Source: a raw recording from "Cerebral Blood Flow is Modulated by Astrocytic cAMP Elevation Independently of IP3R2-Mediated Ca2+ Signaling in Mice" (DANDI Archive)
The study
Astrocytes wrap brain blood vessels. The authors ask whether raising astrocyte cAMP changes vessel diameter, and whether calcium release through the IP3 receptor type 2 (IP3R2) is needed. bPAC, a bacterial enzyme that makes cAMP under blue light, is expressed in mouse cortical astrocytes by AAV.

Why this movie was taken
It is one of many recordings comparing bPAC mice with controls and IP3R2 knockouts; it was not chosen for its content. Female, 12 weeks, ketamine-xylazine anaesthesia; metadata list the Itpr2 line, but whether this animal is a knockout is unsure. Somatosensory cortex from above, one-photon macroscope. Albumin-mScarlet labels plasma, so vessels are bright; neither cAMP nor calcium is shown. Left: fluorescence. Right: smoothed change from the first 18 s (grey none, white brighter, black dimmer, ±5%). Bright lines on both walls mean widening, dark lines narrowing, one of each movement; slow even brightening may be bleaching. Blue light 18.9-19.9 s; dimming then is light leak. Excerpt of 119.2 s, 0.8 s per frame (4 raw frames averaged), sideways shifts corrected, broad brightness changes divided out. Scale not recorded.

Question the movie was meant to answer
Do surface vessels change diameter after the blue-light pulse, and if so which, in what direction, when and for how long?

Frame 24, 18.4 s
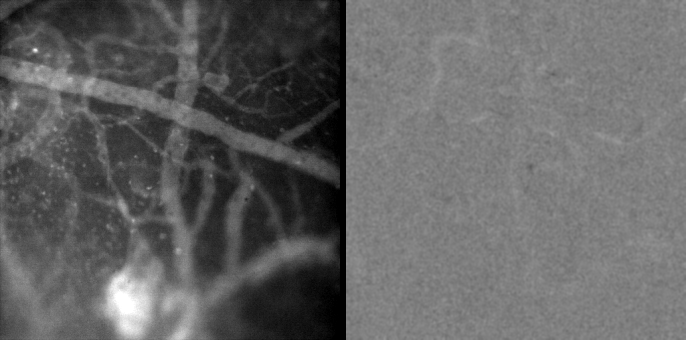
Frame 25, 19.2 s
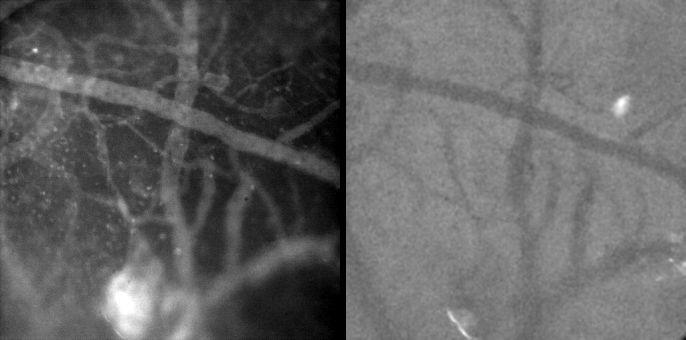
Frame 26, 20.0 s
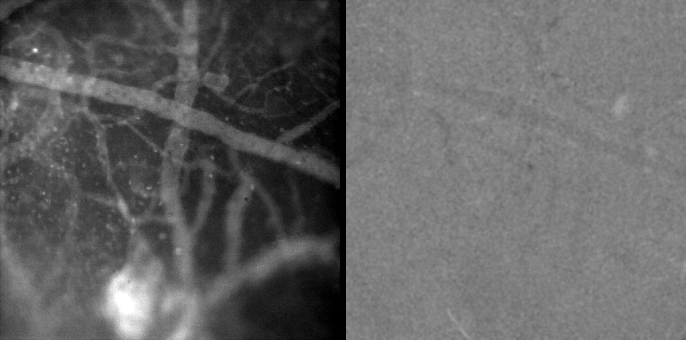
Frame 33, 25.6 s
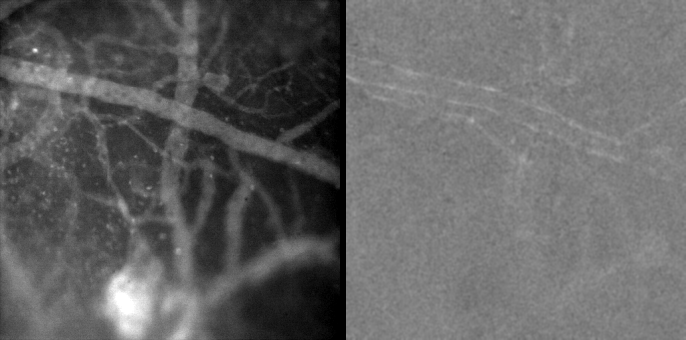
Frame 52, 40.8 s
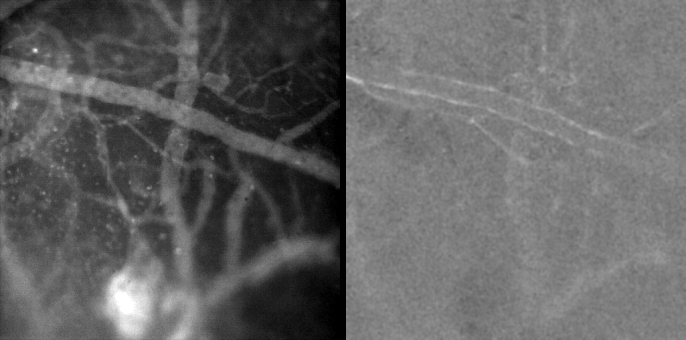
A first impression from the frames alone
Two vessels appear to converge on one limb and take turns carrying plasma-rich blood into it. Seen: at 16.8 s the winding vessel is bright over the trunk and down into a limb leading away below it, while the upper curved vessel is not. At 71-78 s the winding vessel and this limb brighten again. From about 91 s to the end the upper curved vessel and the same limb are bright, while the winding one is not. The notes treated these as two independent vessels, but their lower courses seem to coincide. Inference: a limb that brightens with either partner is best explained as the downstream side of a venular confluence, with plasma-rich, red-cell-poor blood arriving from one tributary and then the other. In other work, uneven red-cell splitting can make microvascular branches switch between cell-rich and cell-poor states. The change from brief flashes to a state lasting at least 28 s resembles such a switch. Since the first flash preceded the light and similar flashes occur in a control mouse, bPAC is not needed.

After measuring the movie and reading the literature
Two small brain vessels merge without fully mixing
Two small vessels on a mouse's brain seem to join, and brightness changes from each, possibly blood with fewer red cells, run along their own side of the shared vessel at times that are largely independent rather than taking turns.

Three decisive tests cannot be run here: red-cell content, fast flow direction, and depth. The claim kept is therefore about where brightness changes appear, with the physiology inferred. One of the reader's two ideas fails: the vessels do not take turns. They correlate weakly and positively (+0.18 to +0.35), the winding vessel stays raised while the curved one is bright, and a curved-vessel flash runs directly into the winding vessel's 71-77 s epoch.

The shared limb survives. The two vessels meet below the trunk and continue as one band that follows both. Within the band, each feeder keeps to its own side. In 8 of 8 clear single-feeder events the expected half brightened more; at a looser threshold it was 12 of 13. The contrast between halves exceeds every one of 625 shifted pairings in both panels. The separation is incomplete, since the curved vessel also reaches the winding vessel's half (0.39-0.49). The stream centres are 5.8 px apart near the junction and 3.3 px apart further on, as slow mixing would give, although the change is a step.

This looks like two venules merging, with blood from each remaining as adjacent streams. Two overlapping vessels or a splitting vessel are not excluded. Timing helps little: 4 of 10 segment pairs show feeder-first delays, 6 include zero, and both steps directly across the junction are null.

Could processing have produced it? The 0.8 s averaging and resizing blur time and width, and so hide delays and widen the overlap; they cannot place two different time courses on opposite sides. The 18 s baseline includes the first flash and shifts its level, but the pattern holds in the left panel and in frame-to-frame differences. The excerpt is 120 s of 320 s, so the late plateau's duration is unknown.

Lumen width does not grow while peak brightness rises 11-24%, so dilation is unlikely. Fewer red cells is plausible; oxygenation or flow speed is possible.

Among nine picks in other movies, two show both feeders: one credible, in another bPAC mouse, and one in a control that is not clean. Seven do not. The first flash precedes the light and controls also fluctuate, so brightness fluctuation does not need bPAC; side-by-side streams are shown in two bPAC mice only. Trunk narrowing as trigger fails (1 of 4 for the winding vessel).

The paper was not available; its record mentions none of this. The nearest opened work simulates red-cell streams merging at a confluence (PMC4735796). What is left is an in vivo example of known mechanics.

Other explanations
1. Two vessels lying side by side or overlapping without joining (0.15). For: peak and shoulder in the mean lumen profile, constant 5-6 px offset over 40 px, and a separation drop that is a step rather than a steady decline. Against: one band in the mean image, overlapping streams, centres closer downstream. Not excluded without depth.
2. Divergent junction with two streams already present in the limb (0.12). For: same still picture; both lags directly across the junction include zero. Against: the 4 of 10 lags excluding zero are all feeder-first; separation falls away from the junction.
3. Brightness set by oxygenation, flow speed or red-cell aggregation rather than red-cell number (0.3; concerns cause, compatible with the streams). Not separable with one colour.
4. Widening (below 0.05): width flat; thickening in depth untested.
5. Reciprocal switch (0.05): r positive, both raised at 91-114 s.
6. Processing, drift or bleaching (0.03 for the side-by-side pattern). See the full report. The slow late plateau of C is more exposed to baseline drift.

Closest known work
Nearest opened: PMC4735796 (passages), a 2-D simulation in which two red-cell streams enter a confluence and merge, with a cell-poor region at the apex. Same: converging geometry, uneven cells across the vessel. Left as new: only an in vivo surface-vessel example with slow, largely independent brightness changes in each feeder; no new principle.

PMC9270315 (passages): model of self-sustained flow and haematocrit oscillations. Same: spontaneous changes between branches. Differs: theory, redundant-vessel motif; reciprocal switching was not found here.
PMC6750893 (passages): mouse cortex in vivo and simulation; anticorrelated velocities at divergent capillary bifurcations. Differs: capillaries and velocity.
PMC9606131 (passages): albumin plasma labels; red cells appear dark. Supports the contrast only.
PMC4605724 and PMC10487464: passages opened, nothing on streams.
PMC5517621: abstract only; microfluidic confluence forms parallel streams.
That streams at low Reynolds number mix slowly is established knowledge.

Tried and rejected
Widening. Reciprocal switch. W silent after 91 s. Whole-frame lag of the limb (none). Trunk-narrowing trigger (1 of 4 for W). Lag repeat in rec_16130187: within feeders 0.22 s [0.15, 0.30] and 0.19 s [0.04, 0.43], but across the junction 1.12 s [-1.6, 8.0], uninformative. Centre-of-mass shift null in the left panel was unusable: undefined values, 15% of shifts as large as the observed 4.9 px; replaced by the partial-correlation contrast. Control junction in rec_16130149: seed at the junction, not clean. First seed in rec_16130187 missed the vessel. Search limit reached.

